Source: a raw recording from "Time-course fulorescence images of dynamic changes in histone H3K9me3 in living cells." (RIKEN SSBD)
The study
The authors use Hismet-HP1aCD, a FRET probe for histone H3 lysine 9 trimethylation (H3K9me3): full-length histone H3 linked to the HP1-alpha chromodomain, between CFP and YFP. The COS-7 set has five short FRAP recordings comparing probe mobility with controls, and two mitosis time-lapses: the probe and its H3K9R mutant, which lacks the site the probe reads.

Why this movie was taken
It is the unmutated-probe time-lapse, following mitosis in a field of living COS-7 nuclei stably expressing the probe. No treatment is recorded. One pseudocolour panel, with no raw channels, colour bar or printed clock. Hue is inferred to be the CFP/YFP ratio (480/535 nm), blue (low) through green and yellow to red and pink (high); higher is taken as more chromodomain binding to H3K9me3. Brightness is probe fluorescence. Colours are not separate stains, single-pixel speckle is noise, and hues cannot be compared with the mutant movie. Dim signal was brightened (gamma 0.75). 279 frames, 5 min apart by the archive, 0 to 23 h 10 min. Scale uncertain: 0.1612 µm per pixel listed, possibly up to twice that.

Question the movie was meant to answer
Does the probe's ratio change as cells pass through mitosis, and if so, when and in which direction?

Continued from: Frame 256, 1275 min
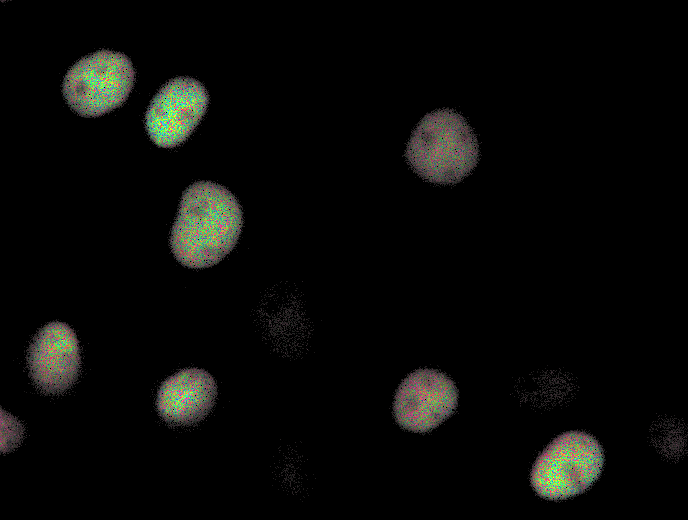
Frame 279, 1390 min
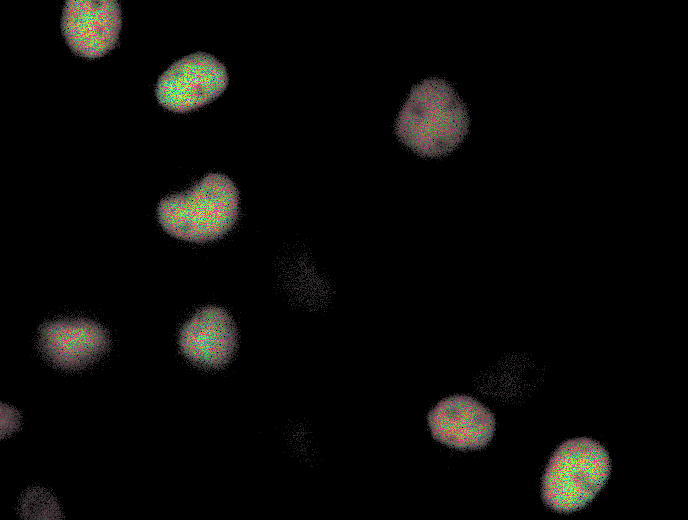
The cells end the recording in interphase, still turning and folding their nuclei. The trio's larger nucleus resumes its turn until about 1330 min, bringing its flank dent round toward its former neighbours. The dent then deepens into a notch by 1390 min, with no probe-expressing cell pressing there; a centrosome with its microtubules could sit in it, but neither is labelled. Nearer the lower-edge nucleus, one of the large cell's daughters acquires a flat, slightly concave side by 1330 min and rounds up again by 1350 to 1370 min. The nucleus that moved in from the opposite edge narrows until about 1365 min, then broadens and blurs, consistent with tilting or lifting; the once-blurred nucleus stays out of its banded state and becomes nearly round.

The notched nucleus reads slightly higher by the end, but so does an unfolded neighbour, so folding need not be the cause. None surges or condenses.

The two usable before-and-after readings agree: the probe ratio leaps in the still-rounded nucleus, steps down partly as chromosomes condense, stays raised on the plate, and returns to near its earlier level within about 10 min of sister separation. H3K9me3 binding is a plausible cause; the K9R mutant must exclude other chromatin changes.

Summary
Hismet-HP1aCD puts an H3K9me3-reading chromodomain on histone H3 itself, so the probe stays on chromatin through division, and chromodomain binding should change its FRET ratio. At 0 min one cell is already in mitosis and reads above most neighbours; its plate stays raised to 45 min and the ratio drops as its sisters separate at 50–55. The brightest nucleus surges at 80–90 min while still smooth, steps down by 95 as its chromosomes condense, keeps about half the rise on its plate (105–135), and is near its starting value by 150, after sisters part at 140. The large nucleus repeats this: it leaps at 765–775 min, stays high through prometaphase and plate (790–825), and falls at 840–845, after sisters part at 830. A very faint cell also divides, splitting its plate at about 805–815 min, too dim for a ratio. Daughter chromatin then unpacks without a second surge. Interphase nuclei turn, bend and recover throughout, probably under cytoskeletal force, with no surge; the large one spins about four turns before dividing. All interphase ratios also drift upward over the day, by roughly a third to a half of the colour scale, which an imaging effect could explain.

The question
Answered for direction and timing, not for cause. The probe ratio rises abruptly, within about 5–10 min before visible condensation (80 and 765 min), falls partly at condensation, stays raised to metaphase, and returns to near interphase values within about 10 min of sister separation in all three measurable cells (50–55, 145–150, 840–845 min). Neighbours do not surge or fall alongside. In the companion K9R movie, the one dividing cell does the opposite: no premitotic rise, a drop as chromosomes condense (115–135 min), and recovery after its sisters separate at 160. So the wild-type surge, raised plate and anaphase fall depend on lysine 9 and are not a general effect of compaction, while the step down at condensation need not involve it. H3K9me3 binding is the leading explanation, but other lysine 9 states are not excluded. Only two cells give a before-and-after reading and one mutant cell a control, the third lacks an earlier baseline, and pseudocolour with drift prevents true ratio measurement.

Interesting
1. The ratio leaps within one or two frames, then falls in two steps, at condensation and at anaphase; the mutant falls only at condensation and then recovers. Serine 10 phosphorylation or compaction may set the first fall, and loss of H3K9me3 binding the second. Confidence is moderate for the pattern, low for the causes. Raw-channel ratios from many cells, aligned to anaphase and sampled each minute, with K9R and S10A probes and brief Aurora B inhibition, would test this.

2. The large nucleus rotates about four turns in one direction between roughly 165 and 760 min, with one brief reversal, carrying its nucleolus round until just before mitosis. Rotation is near certain from the internal landmark; dynein and microtubules as the motor is a guess. Labelling centrosomes and microtubules, then inhibiting dynein or disrupting LINC complexes, would test it.

3. The large cell's sisters spread unequally: one is broad by 895–910 min, while the other is small and hazy until about 880 and still covers about a fifth less area at 935 and 980. This could mean unequal decondensation, or merely different reattachment and flattening. Confidence is moderate for the difference, low for its cause. Z-stacks with a DNA dye and lamin marker would separate chromatin volume from flattening.

